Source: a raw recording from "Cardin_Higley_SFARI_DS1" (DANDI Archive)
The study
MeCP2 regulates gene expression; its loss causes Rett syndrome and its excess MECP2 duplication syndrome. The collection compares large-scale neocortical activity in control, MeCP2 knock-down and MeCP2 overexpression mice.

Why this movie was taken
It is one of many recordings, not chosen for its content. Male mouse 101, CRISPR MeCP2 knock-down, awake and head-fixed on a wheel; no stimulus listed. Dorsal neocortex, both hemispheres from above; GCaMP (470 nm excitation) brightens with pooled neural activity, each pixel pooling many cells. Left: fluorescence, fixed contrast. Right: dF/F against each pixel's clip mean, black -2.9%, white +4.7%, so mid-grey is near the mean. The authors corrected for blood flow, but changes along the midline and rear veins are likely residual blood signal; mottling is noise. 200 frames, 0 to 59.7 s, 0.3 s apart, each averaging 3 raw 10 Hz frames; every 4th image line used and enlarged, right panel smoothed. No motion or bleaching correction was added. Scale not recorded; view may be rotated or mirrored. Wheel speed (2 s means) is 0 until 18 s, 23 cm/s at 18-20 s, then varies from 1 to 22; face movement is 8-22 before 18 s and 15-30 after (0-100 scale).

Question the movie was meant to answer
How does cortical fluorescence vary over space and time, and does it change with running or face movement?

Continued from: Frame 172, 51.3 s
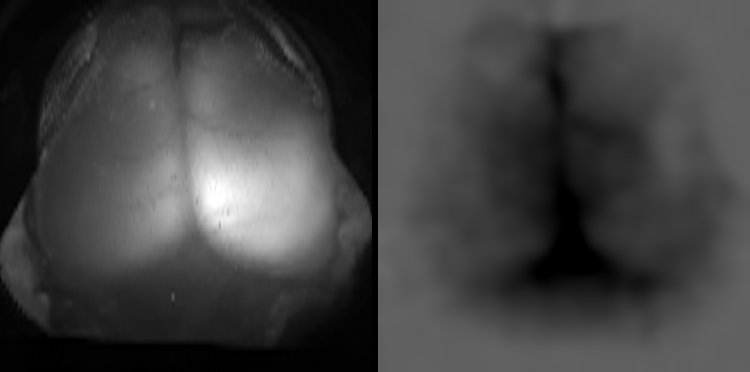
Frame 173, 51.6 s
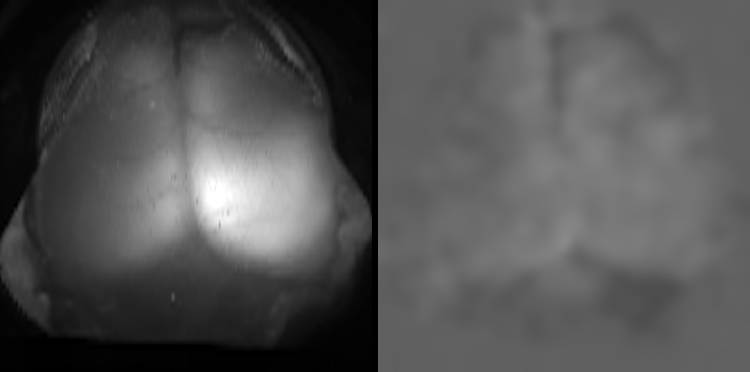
The cortex leaves its longest low in a single 0.3 s step. Both hemispheres climb from roughly 1-2% below their means to between zero and 0.8% above, while the midline and venous junction rise from the display floor, the junction by about 3.5% or more. The largest recovery follows the sinus and includes tissue behind the cortex, so a sudden venous change probably contributes alongside renewed shared drive to neurons. The increased blood volume I favoured at 51.3 s would usually clear more slowly, so a pressure change in the sinuses, or neuronal recruitment with scattered light, explains this step better. The wheel averages only 1 cm/s from 50 to 52 s, so a sustained run did not cause it, though a brief movement could be hidden in that average.

The rear margin of the strongly labelled hemisphere stays about 0.5-1% low beside a thin bright rim at the junction. Surface features do not shift enough to produce such paired edges, so blood in the transverse sinus is the likelier source of the dark band. The lateral patch that had recovered early remains only marginally above its surroundings, so local firing there is still uncertain.

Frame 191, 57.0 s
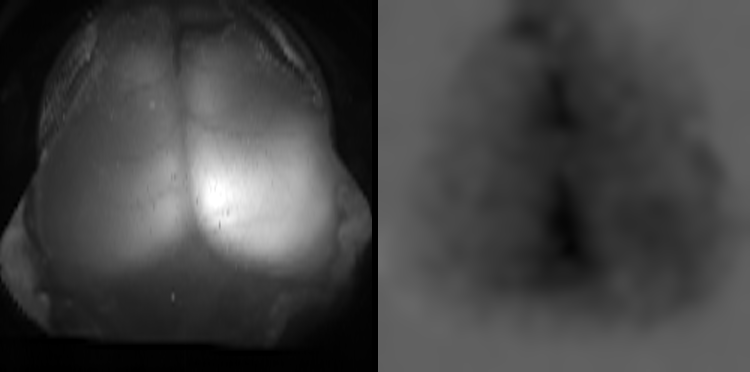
The cortex and the venous sinuses separate for a moment, then share two lows with a recovery between them. At 51.9 s the junction falls more than 2% below its mean, yet central and rear lateral cortex of the strongly labelled hemisphere stay about 0.7% above theirs, so GCaMP there is probably reporting neurons rather than a venous shadow. From 52.5 to 54.3 s most cortex drifts to 0.5-1% low while the wheel averages about 3 cm/s, with the junction near the display floor and darkening along both rear margins. Cortex then recovers at 54.6 s and peaks at 54.9 s, 1-1.5% above its mean in the strongly labelled hemisphere and just under 1% opposite, in a period when the wheel average returns to 10 cm/s. That rise outlasts the junction's own recovery: at 55.2 s the hemisphere is still raised while its rear margin is low. Run-related drive to neurons probably contributes.

At 57.0 s both hemispheres are 1-1.5% low as wheel speed averages 4 cm/s and face movement drops from 25 to 16, and the darkest zone extends forward along the rear midline, fading toward the cortical edges. The rear lateral cortex that dipped before the run forms a separate darker patch, so neurons there, perhaps visual, may be quieting too.

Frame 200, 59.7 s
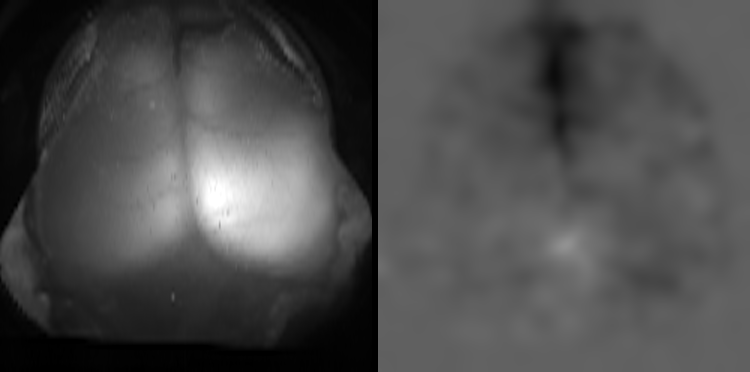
The cortex sinks into a deep low centred on the venous junction while the mouse moves slowly, then recovers within 0.6 s. From 57.6 to 58.2 s the display floor spreads from the junction over rear medial cortex in both hemispheres, while lateral cortex stays about 1-2% low. The separate rear lateral patch I noted at 57.0 s merges into this shading, so local quieting there is less certain. Venous filling or pressure probably dominates.

At 58.8 s the strongly labelled hemisphere's central and rear cortex is already 0.1-0.7% above its mean, the other hemisphere is only at its mean, and the sinuses remain as a thin dark Y; by 59.1 s both are slightly raised. The strongest rise, nearly 1%, ends near the front border of the strongly labelled territory. That favours GCaMP reporting renewed shared drive, since blood absorption alone should not follow labelling. By 59.7 s cortex is about its mean, but the front midline is dark and the junction 1% above, repeating their opposition.

Since running began, cortical fluorescence has followed wheel speed closely in 2 s averages (r about 0.9, also without the fast run itself), and face movement somewhat less closely (about 0.8). Fast swings ride on that relation. Removing the two sinus signals weakens it to about 0.5, so neuronal and vascular responses to running remain mixed.

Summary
Neurons across the dorsal neocortex share thalamic, neuromodulatory and callosal drive, so areas in both hemispheres tend to become active together. Their firing admits calcium, which GCaMP reports as pooled brightness. In this MeCP2 knock-down mouse, cortex at rest alternated between quiet and brief bilateral rises at 1.8, 3.9-4.5, 9.3-9.6 and 14.7 s; the 3.9 s burst shifted from central to rear areas within 0.3 s. From 11.7 to 17.1 s rear areas, mainly in the strongly labelled hemisphere, sank below their mean. The largest widespread burst began at 17.4 s, just before recorded wheel speed rose, and fell sharply by 18.3 s. Rear areas peaked again at 18.9-19.2 s, and a smaller rise lasted until the mouse slowed near 22 s. Cortex then rose when the mouse sped up (27.0, 44.4, 54.9 s) and sank when it slowed or nearly stopped (24, 39, 48-51 and 58 s). The lows were deepest along the venous sinuses at 39.0-39.3 s and probably mix neuronal quieting with venous filling or pressure. Cortex ended near its mean.

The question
Yes, with limits. Cortical fluorescence varies mainly as fast swings shared by both hemispheres (3.9, 9.3, 14.7, 35.1 s), with added rear-lateral changes (16.8, 19.2 s) and separate midline and venous signals (30.3, 59.7 s). Running onset coincides with the largest burst (17.4-18.0 s). From 18 s on, 2 s averages of cortical fluorescence follow wheel speed (r = 0.93, or 0.89 with slow trends removed), about 1.2% per 10 cm/s, and also follow face movement (r = 0.79). Before the run, face movement showed no such relation. Part of the relation is not neuronal: the sinuses follow speed too, and removing their signals lowers r to about 0.5. Speed is also not the whole story, because the mouse stood still before the run with cortex about 0.3% above its mean but sat about 1% below during later slow spells; an uncorrected downward trend or a lasting vascular change could explain that. A control mouse and another recording of this animal show the same link with running, so it does not depend on MeCP2 knock-down, and no MeCP2 effect can be shown here.

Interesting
First, the deep lows came when the mouse nearly stopped (38-40, 48-52 s), and were largest along the sinuses. Running lowers haemoglobin in large draining veins of other mice (PMC11931294), and calcium-insensitive GFP also changes by about 1% at locomotion onset (PMC12119086), so stopping could darken cortex without any change in firing. Arousal-linked firing probably falls too. My confidence in the link to speed is high, and in its cause low. GFP-only mice, plus 10 Hz wheel and pupil traces, would separate them.

Second, the front midline and venous junction often changed in opposite directions (25.8, 33.6, 59.7 s) but sometimes together (27.3, 34.2, 35.1 s). Surface features shift by less than a fiftieth of an image line, too little to explain these swings, so venous filling or pressure is more likely than sideways movement; movement in depth is untested. I am fairly confident this is mainly non-neuronal. Reflectance imaging and abdominal muscle recording could test it.

Third, rear-lateral changes were stronger in the brightly labelled hemisphere (16.8, 19.2 s), in raw fluorescence as well as dF/F. Sparse labelling opposite probably dilutes the same activity, although a real hemispheric difference is possible. My confidence is moderate. Histology for GCaMP and MeCP2, plus bilateral visual stimulation and electrical recording, would distinguish these.

